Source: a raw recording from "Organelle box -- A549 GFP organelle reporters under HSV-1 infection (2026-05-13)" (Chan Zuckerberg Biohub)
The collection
Live A549 human lung adenocarcinoma cells, each well carrying one GFP-tagged organelle marker, were filmed uninfected or with mCherry-tagged herpes simplex virus 1 (HSV-1) at MOI 3. For this marker there are 9 uninfected fields (well D4) and 16 infected fields (well C4). Fields of one well may overlap and are not independent replicates.

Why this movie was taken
It is one uninfected control field from well D4, not chosen for what it shows. Top left: GFP-tagged EEA1, a marker for early endosomes, as a maximum projection that may not span the whole cell depth. Top right: label-free phase reconstructed from brightfield, one plane. Bottom left: the viral mCherry channel, one plane; no virus was added here. Bottom right: Hoechst (DNA), one plane. Spinning-disk confocal, 0.352 µm per pixel; 8 frames, every 3 h from 0 to 21 h, timed from virus addition to the infected wells. Cells can move, divide or detach unseen between frames. Fluorescence is shown with fixed contrast and gamma 0.7, and the brightest parts can saturate; bleaching, drift and focus are not corrected.
Question the movie can help with: how do the EEA1 signal, cell shape, cell coverage and nuclei look over 21 h without virus, as a baseline for the infected fields?

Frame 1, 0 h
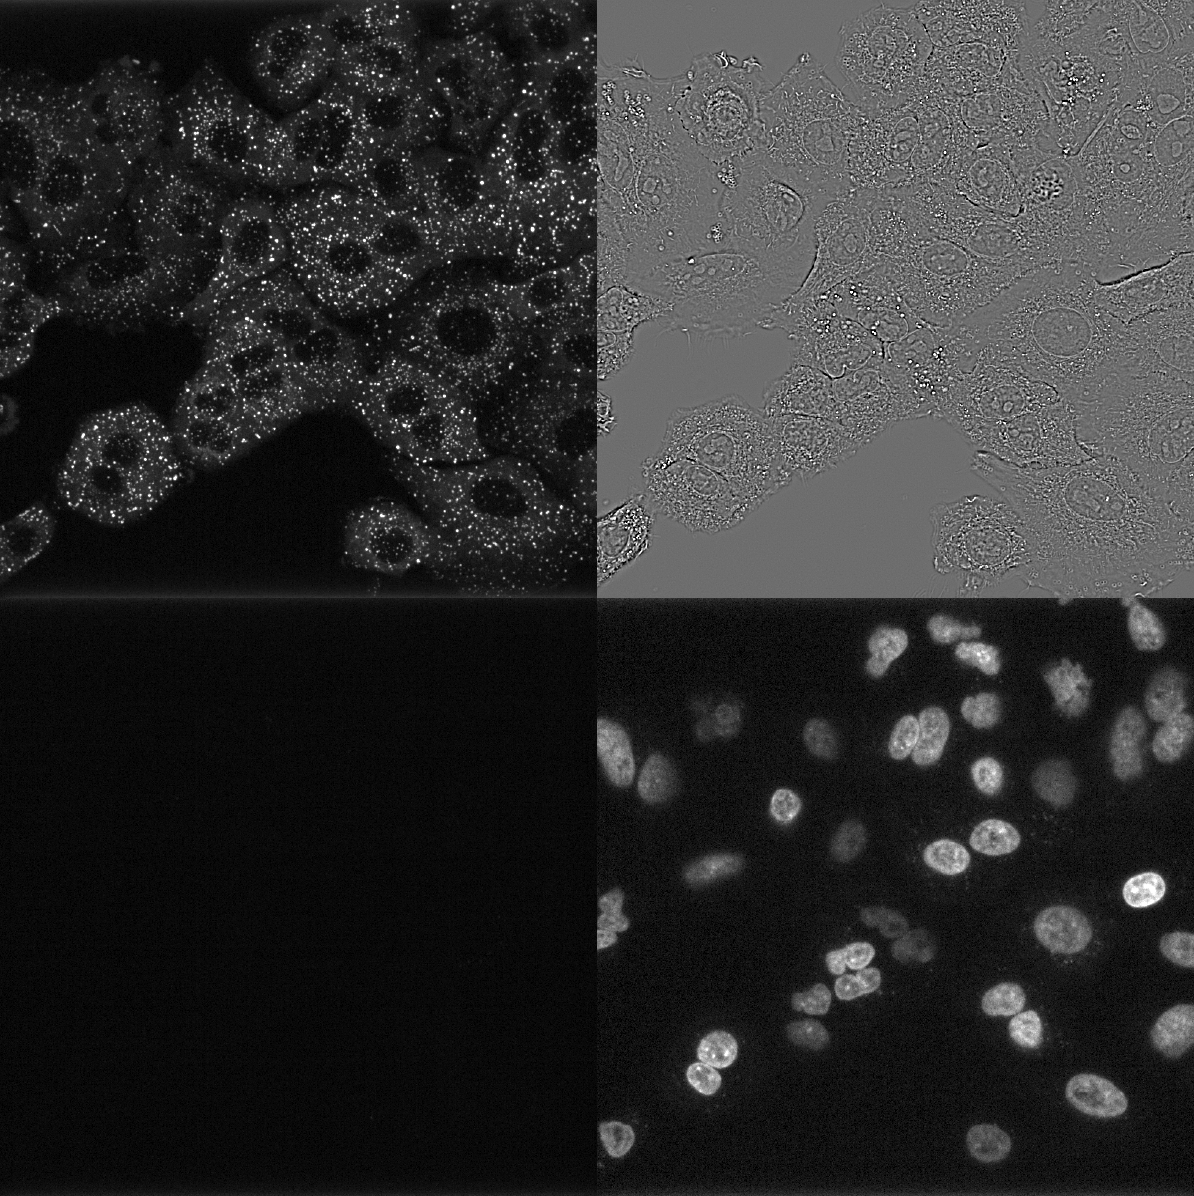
These A549 cells, an epithelial line from a lung adenocarcinoma, are sorting what they take up from their surroundings. EEA1 is a tether that binds Rab5 and the lipid PI3P on early endosomes, helping incoming vesicles dock and fuse before cargo is recycled or sent to lysosomes. In other work, HSV-1 enters cells by fusion at the surface or after endocytosis, depending on cell type, and later borrows endocytic membranes for its envelope. The infected wells test whether the virus disturbs this compartment; this field shows what culture and imaging alone do.

At 0 h the endosomes look dispersed: each cell holds many separate EEA1 puncta throughout its cytoplasm, over a faint haze that is probably unbound cytosolic protein, and its nucleus is largely free of them. The cells are spread in a patchy sheet with open substrate below it, so they have room to migrate and grow. Some contain clusters of round vesicles in phase, which the marker does not identify. Nuclei vary from smooth ovals to lobed shapes, so irregular nuclei exist here without virus. Close pairs could be recent daughters or binucleate cells; a phase boundary between the lower-left pair favours two cells. The mCherry channel is dark, as expected.

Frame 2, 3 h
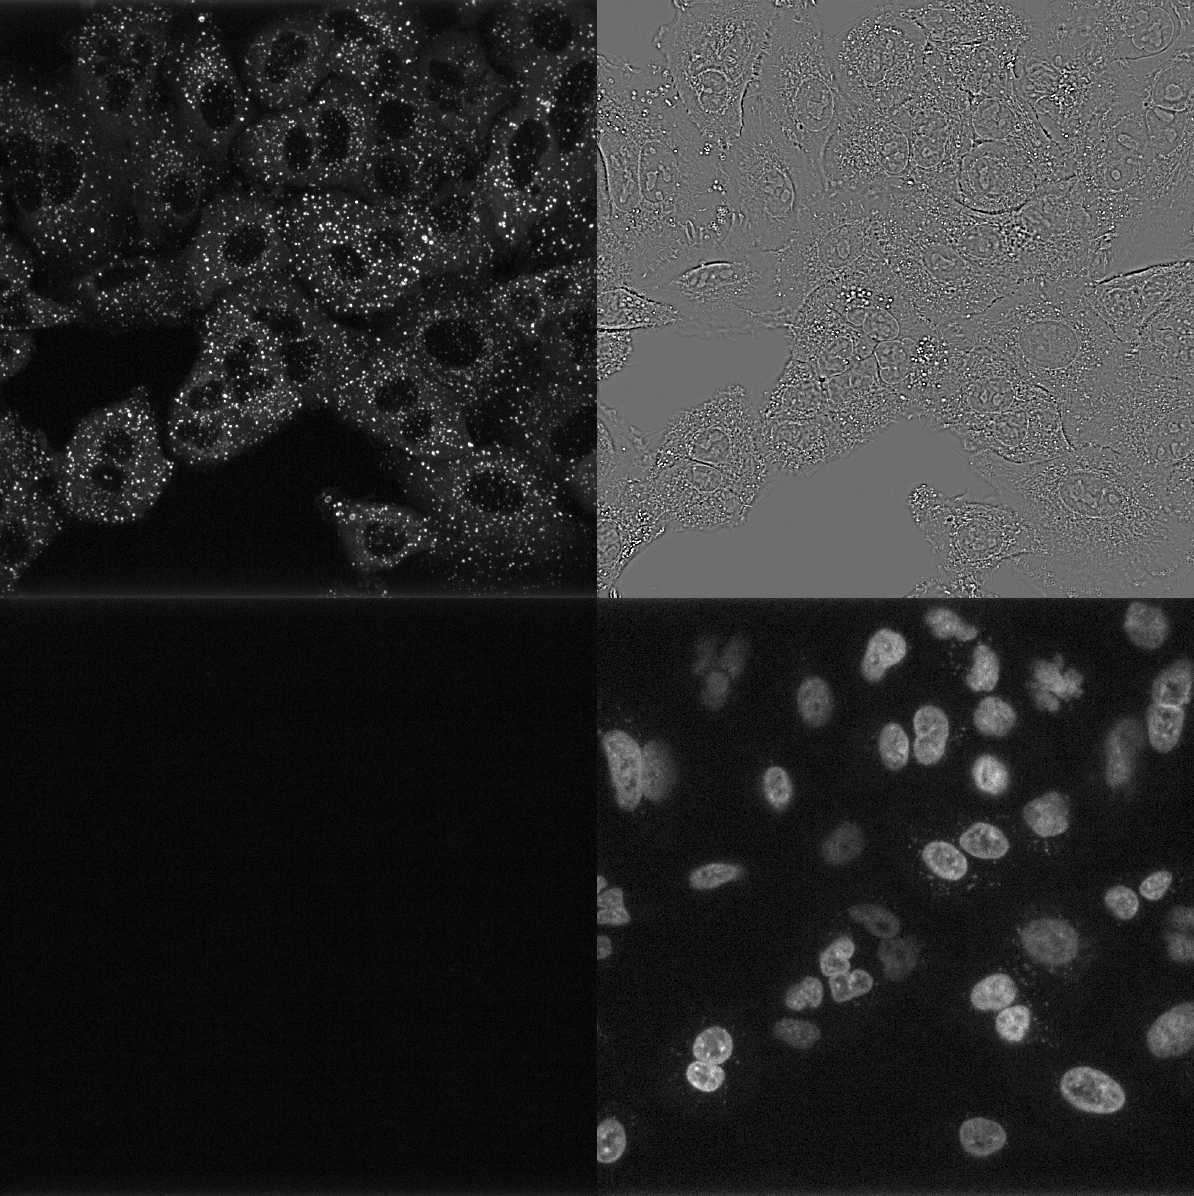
The sheet is still growing and rearranging. One cell at its right side probably divided: its bright, single nucleus has been replaced by two smaller, dimmer nuclei, with a phase boundary now between them. That fits a G2 cell sharing its DNA between daughters, although mitosis fell between frames and replacement by migrating neighbours is not excluded. Both putative daughters contain EEA1 puncta, as expected if endosomes are partitioned at division.

Elsewhere, the isolated cell by the gap extends a tapered protrusion. Unusually large EEA1-coated vesicles have gathered in it, at least one resolved as a ring about 2 µm across. They are probably macropinosomes, formed when edge ruffles engulf fluid, and in other work such vesicles gain the lipid PI3P as they mature (PMC8325962). A compact upper-left cell has probably spread outward, and most of the bare substrate beside it is now covered. In other cells the endosomes stay scattered despite these shape changes. The strongly lobed nucleus near the upper right has become more deeply divided into lobes, showing that marked nuclear distortion can develop without virus.

Faint Hoechst puncta are now clearer around several nuclei; they may be mitochondrial DNA or dye trapped in acidic organelles, so they are not evidence of viral DNA here.

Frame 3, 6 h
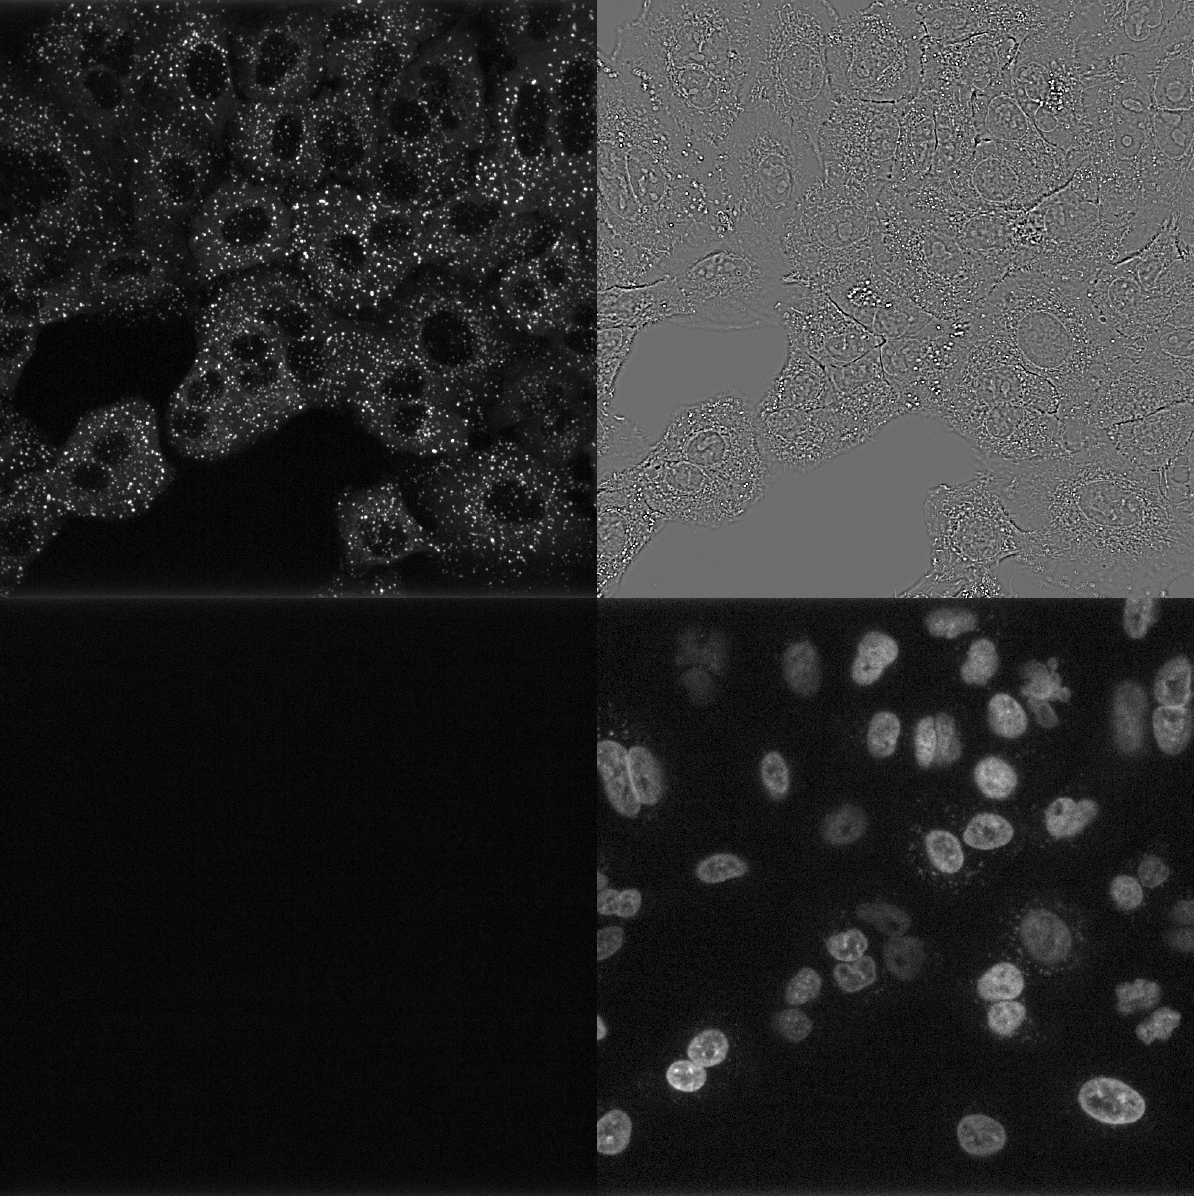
The sheet is still proliferating: two more cells have probably divided since 3 h. Near its right edge, a single large nucleus is replaced by two smaller, irregular nuclei, with a phase boundary apparently between them. Their folded outlines fit daughters whose envelopes have recently re-formed around decondensing chromosomes, although mitosis itself was missed. Among the upper cells, right of centre, one broad, notched nucleus has become two narrow nuclei lying side by side, with a sharp new phase boundary between them. In each place the two nuclei together carry about as much Hoechst signal as the one before, as expected when one cell shares its DNA. EEA1 puncta occupy the cytoplasm around both pairs. The putative daughters from the earlier division remain paired.

Cells beside the gap keep remodelling their edges. The isolated cell has withdrawn its tapered protrusion, its large EEA1-coated vesicles are no longer seen, and it has become broader and more polygonal, probably by shifting its adhesions and actin-driven edge activity. The lower-left pair has moved closer to its left-hand neighbours, but the large gap remains open.

Early endosomes stay numerous and scattered through these changes, with no sustained clustering or loss. The lobed upper-right nucleus remains distorted, and another nearby has become more indented, so nuclear shape alone would be a poor sign of infection.

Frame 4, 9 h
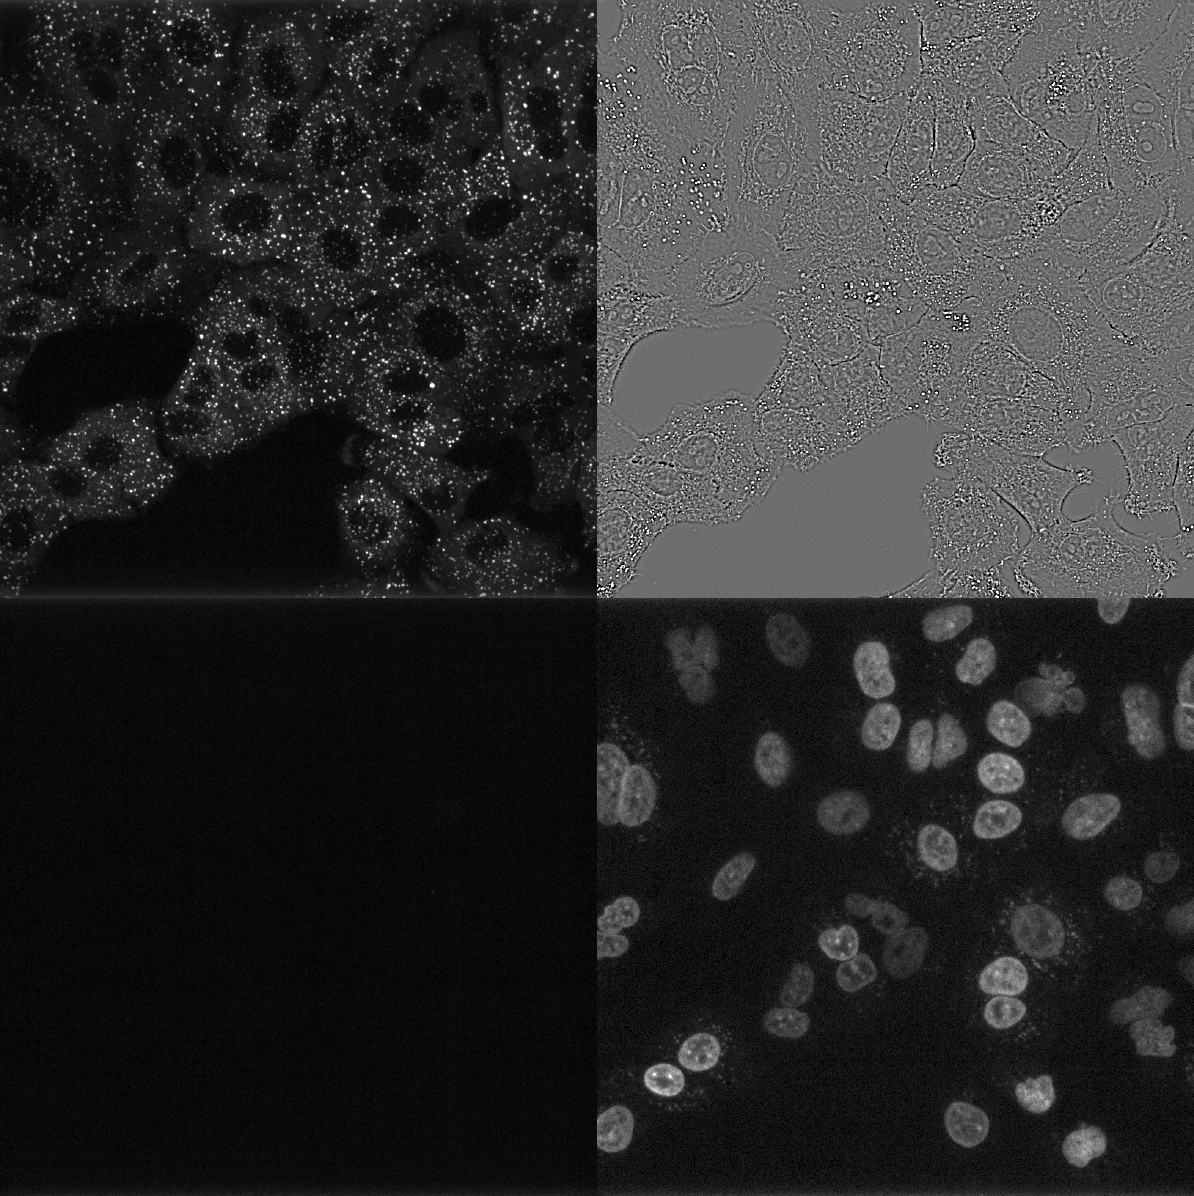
The sheet is still dividing, with the clearest case so far at the lower right. The large, bright nucleus of a broad cell there has been replaced by two smaller, irregular nuclei in separate cell bodies, both with EEA1 puncta. Mitosis itself was missed, but the lumpy outlines again fit recent exit from it. Bare substrate has opened around this putative pair where the mother was spread. Probably she loosened her contacts and rounded up to divide, and the daughters have not fully respread. So small gaps in the sheet can arise without virus or cell death.

Nuclear shape is also reversible: a folded nucleus in the right half of the sheet is now a smooth oval, perhaps as forces from its cytoskeleton or neighbours eased. The multilobed upper-right nucleus remains distorted. The lower-left pair's nuclei have moved apart, further favouring two cells.

Early endosomes stay numerous and scattered, with no sustained clustering, so their organisation persists through this remodelling.

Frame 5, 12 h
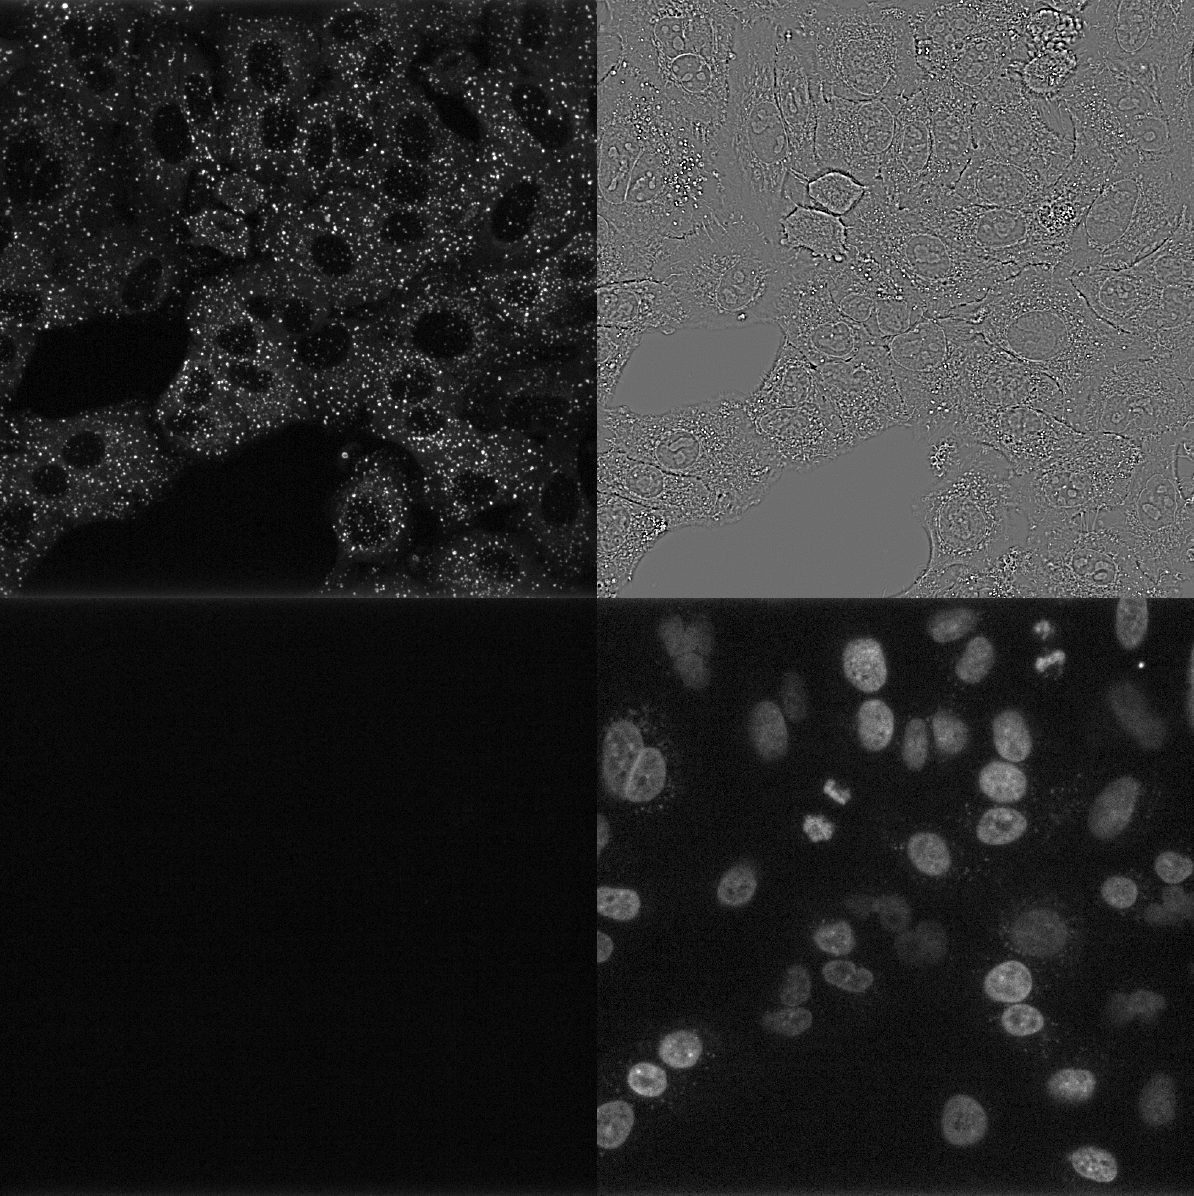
The sheet has now been caught dividing. Left of centre, a broad cell with a single oval nucleus has become two compact, sharply outlined cells, each holding a small, dense chromatin mass. This fits telophase, with chromosomes separated but not yet decondensed. Both keep EEA1 puncta about as bright and as densely packed as in interphase neighbours, so early endosomes are shared out rather than lost.

In the upper right, the cell with the multilobed nucleus has probably also entered mitosis: two condensed masses in rounded, blebby bodies lie just beside its former position, and a small gap has opened there. EEA1 puncta in these bodies are unusually faint, as they already were in the multilobed cell at 9 h, which supports the link and makes mitosis alone a poor explanation for the faintness. The masses look unequal, which may mean uneven segregation, one plane cutting them differently, or a dying cell.

The lower-right daughters have respread, their nuclei have smoothed, and the gap around them has largely closed, supporting the 9 h reading. Elsewhere endosomes stay scattered; in the cell beside the large gap they concentrate around the nucleus, leaving its thin margin sparse.

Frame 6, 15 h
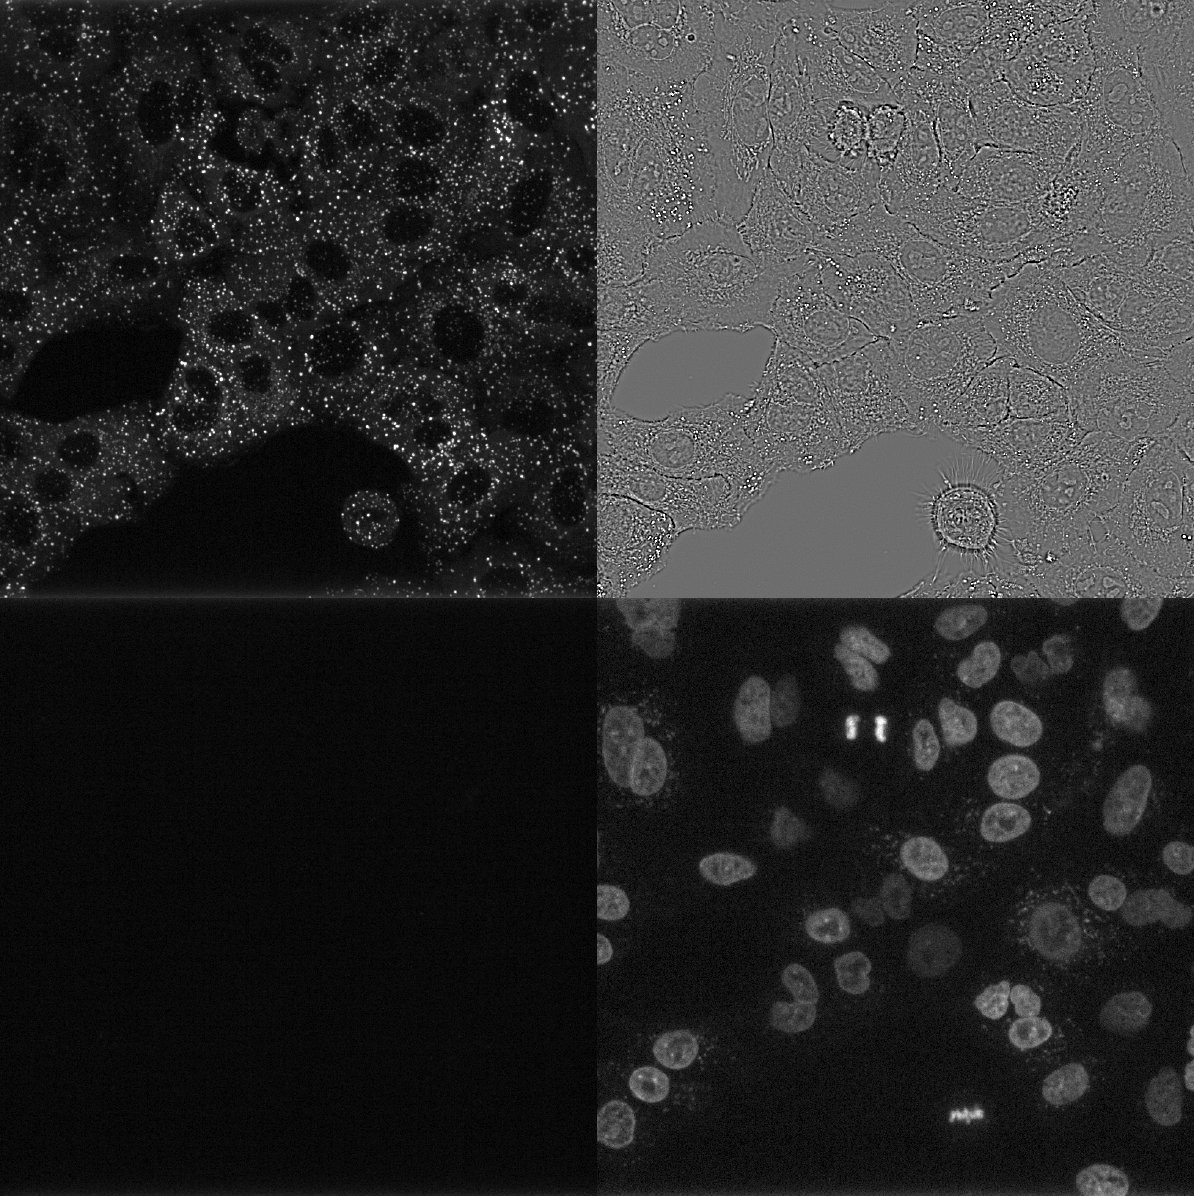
The sheet now shows two mitotic stages. Beside the large gap, the cell whose endosomes ringed its nucleus at 12 h has rounded up, with its chromosomes aligned on a metaphase plate. Radiating retraction fibres probably still tether it to its former footprint. Its EEA1 puncta remain numerous, now spread through the rounded body. Near the upper centre, another cell is in late anaphase or telophase: two parallel chromosome plates lie in paired, blebby bodies, with a gap around them.

The earlier divisions have progressed. The telophase pair left of centre has respread, with decondensed nuclei and abundant EEA1 puncta. The questionable upper-right masses are replaced by two small, lobed nuclei in flattened cells, favouring completed mitosis over death. Two more divisions were probably missed, above the anaphase cell and at the lower right, where single nuclei have become pairs.

So without virus, rounding, blebbing, condensed chromatin and local gaps arise from division, while endosomes elsewhere stay scattered.

